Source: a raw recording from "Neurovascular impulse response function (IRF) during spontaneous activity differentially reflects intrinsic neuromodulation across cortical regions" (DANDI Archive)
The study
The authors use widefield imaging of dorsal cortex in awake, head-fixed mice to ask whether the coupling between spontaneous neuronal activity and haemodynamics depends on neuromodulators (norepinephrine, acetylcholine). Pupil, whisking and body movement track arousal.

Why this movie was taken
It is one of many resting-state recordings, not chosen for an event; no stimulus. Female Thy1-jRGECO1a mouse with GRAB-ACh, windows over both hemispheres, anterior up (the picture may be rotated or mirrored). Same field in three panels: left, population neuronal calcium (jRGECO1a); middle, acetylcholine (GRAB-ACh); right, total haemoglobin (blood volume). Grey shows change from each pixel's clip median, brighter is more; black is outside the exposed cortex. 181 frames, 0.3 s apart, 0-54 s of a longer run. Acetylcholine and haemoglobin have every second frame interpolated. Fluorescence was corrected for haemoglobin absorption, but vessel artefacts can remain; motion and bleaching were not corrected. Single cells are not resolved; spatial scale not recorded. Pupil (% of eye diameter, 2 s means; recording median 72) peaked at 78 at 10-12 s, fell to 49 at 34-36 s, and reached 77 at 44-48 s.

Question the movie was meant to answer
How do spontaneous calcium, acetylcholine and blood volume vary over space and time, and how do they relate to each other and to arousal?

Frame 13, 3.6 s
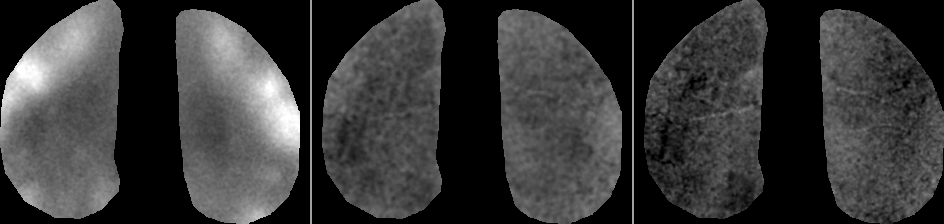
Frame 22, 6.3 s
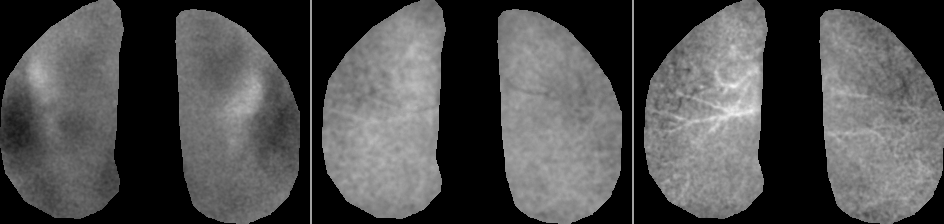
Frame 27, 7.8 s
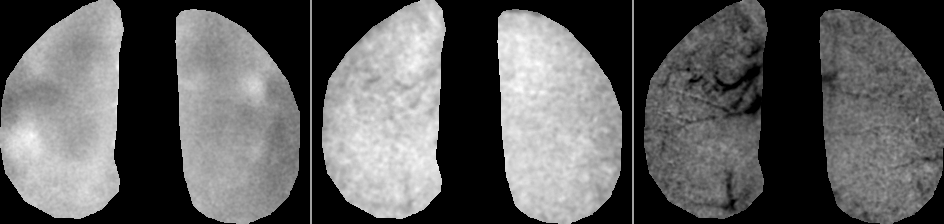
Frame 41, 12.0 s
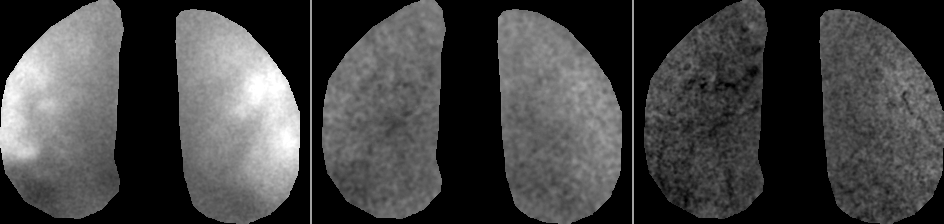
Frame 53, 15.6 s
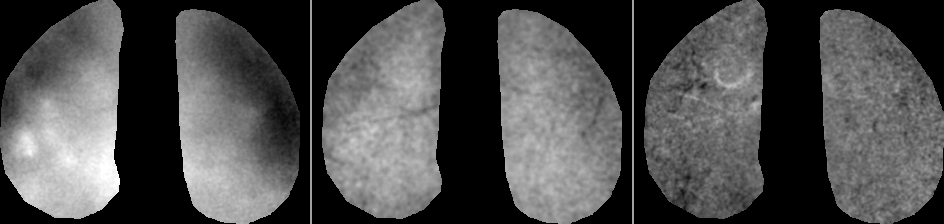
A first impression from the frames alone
Paired lateral pyramidal bursts tend to follow acetylcholine peaks by about 1 to 2.5 s, as acetylcholine falls. Seen: GRAB-ACh peaks or pulses near 1.8, 10.2, 15.6, 19.2, 23.4 and 39.6 s are followed by lateral calcium activity at about 3.0-3.6, 12.0, 17.4, 21.3, 25.2 and 42.0-42.3 s, with acetylcholine by then lower, often near or below usual. Several of these cycles begin with posterior or medial calcium activity. The notes treat the posteromedial-acetylcholine pairing and the lateral bursts separately; together they suggest an ordered sequence. Inference: lateral sensorimotor networks could rebound as cholinergic tone withdraws, or both could follow a movement bout, for example an orofacial action at its end. Lateral bursts are frequent, so chance alignment is a serious alternative.

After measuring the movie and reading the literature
Lateral calcium bursts do not reliably follow acetylcholine peaks
In a resting mouse, flashes of nerve-cell activity at the sides of the cortex followed six hand-picked acetylcholine peaks, but counting every peak only 6 of 13 were followed 0.9 to 2.4 seconds later (chance 7.3), and none of five other recordings showed a reliable excess.

What could not be tested comes first: behaviour is available only as 2 s means, nothing was manipulated, and each movie is a 54 s excerpt. Cause is therefore untested.

The claim is that lateral calcium bursts in both hemispheres follow acetylcholine peaks by 1 to 2.5 s, as acetylcholine falls. Its ingredients are seen. The listed acetylcholine peaks exist, the two lateral strips move together (r=0.73), and 4 of 6 listed bursts are high on both sides. At 17.4 and 25.2 s they are not. After the reader's own six peaks, lateral calcium is indeed high (0 of 152 shifts as high; lateral minus rest p=0.013), but those peaks were picked together with the bursts.

Counting every peak, the rule fails. Only 6 of 13 peaks are followed by a paired burst at 0.9-2.4 s, against 7.3 by chance, and 7 of 17 bursts follow a peak, against 7.9. One of eight earlier pairing tests reached p=0.039, uncorrected. A link to about half of the peaks could be missed: power was 40-71%.

A shorter ordering does survive in this clip. On measured acetylcholine samples, lateral minus rest follows acetylcholine at +0.6 s (r=0.42) and +1.2 s (r=0.32), with no shift as large, but not at +1.5 s or later. Raw lateral calcium stays correlated to +2.1 s. Fourteen of 17 bursts fall on the falling limb (p about 0.01, uncorrected). Removing movement, whisking, pupil and haemoglobin leaves r=0.26 (p=0.046). In 2 s bins lateral excess follows movement one bin later (0.49) while acetylcholine moves with it (0.52), which favours a shared movement bout over cholinergic rebound. Whisking does not show the same for the lateral excess.

It repeats in 0 of 5 other movies. Over all five acetylcholine clips, 31 of 76 peaks are followed, against 38.8 by chance (summed). In two other mice the relative lateral signal is lower, not higher, at +1.2 s. Weak hints in the one-hemisphere mice do not reach 0.05 (p=0.06-0.08).

The best reading is that frequent bursts ride on a shared calcium-acetylcholine fluctuation and that convenient pairs were chosen. The nearest paper opened uses the same indicators and reports high spontaneous calcium-acetylcholine correlation (PMC11177117); cholinergic axons track movement and arousal (PMC10238096, PMC5105162). The source record does not describe such bursts; its paper was not found. What is left as new is a 0.6-1.2 s lateral lag in one clip of one mouse, so the score is low.

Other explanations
1. A movement bout drives ACh at once and lateral calcium later.
For: in 2 s bins, movement correlates with ACh in the same bin (0.52) but with lateral minus rest only in the next bin (-0.13 then 0.49; none of 25 shifts as large).
Against: one clip, 27 bins; whisking does not show it for lateral minus rest (0.25, p=0.25); rest of cortex also rises in the next bin (0.51); lateral minus rest keeps r=0.26 after movement, whisking, pupil and haemoglobin are removed (p=0.046). Face video absent.
About 35% as a contributor (can coexist with the main reading).

2. Clip-specific short ordering: lateral calcium trails ACh by 0.6-1.2 s, whatever its cause.
For: r=0.42 and 0.32, 0 of 152 shifts; 12 of 12 strip definitions agree on 0.6 s.
Against: 0 of 5 other movies; the nearest is the same mouse, +0.6 s r=0.18, p=0.08.
About 20% that it is more than one clip's coincidence.

3. Haemoglobin absorption left in GRAB moves the apparent ACh peak.
For: ACh-haemoglobin r=0.50 here, 0.87 in the same-mouse clip; vessels show in the GRAB panel.
Against: lateral r stays 0.66 after regression.
About 30% as a partial contributor.

4. Rebound as cholinergic tone withdraws.
For: falling-limb excess in this clip.
Against: ACh averages 0.3-1.0% above its median at bursts, not low; falling-limb share is not significant in any other clip (22-67%); no manipulation.
About 3%.

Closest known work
Nearest: PMC11177117 (opened by keyword): jRGECO1a plus GRAB-ACh3.0 widefield imaging in awake mice. Same: indicators and preparation; it reports high correlation of spontaneous calcium and ACh in secondary motor cortex, and discusses crosstalk. Differs: the passages read give no lateral bursts ordered after ACh peaks. What would be left as new is a lateral excess 0.6-1.2 s after ACh, seen in 1 of 5 ACh clips.

PMC10238096 (opened by keyword): cholinergic axons across dorsal cortex track whisking and walking. Differs: axons, no population calcium bursts in the passages read.

PMC5105162 (opened by keyword): cholinergic and noradrenergic axon activity precedes pupil dilation. Differs: no widefield calcium pattern in the passages read.

PMC13251989 (opened by keyword): arousal and ACh in sensory and prefrontal cortex; only Methods passages read.

PMC11281783 (abstract only): cholinergic axons in visual cortex give a locomotion signal; stimulating them alone did not drive local activity.

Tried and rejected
An early panel slicing was offset by 10 px and corrected before any measurement used here. Also tried: raw lateral versus lateral minus rest; high-pass; haemoglobin regression; removing the two tonic ACh epochs (lateral minus rest then 0.35 at +0.6, 0.21 at +1.2, -0.06 at +1.8 s); halves; 12 strips; two burst thresholds; posterior-to-lateral order (max r 0.18 at -3.9 s, p=0.67) and rest-to-lateral order (peak at lag 0); measured ACh samples only, the reader's own six peaks, movement, whisking and pupil. Only the six chosen peaks, and lags of up to 1.2 s in this clip, favoured the claim for lateral minus rest.

Could not be run: sub-second behaviour, face video, other runs in full, cholinergic silencing. Excerpting matters: these are 54 s clips with 7-25 peaks each. Subtracting a clip median or smoothing by 1.5 px cannot create a lag; ACh interpolation was excluded as the cause; residual haemoglobin correction could shift it.

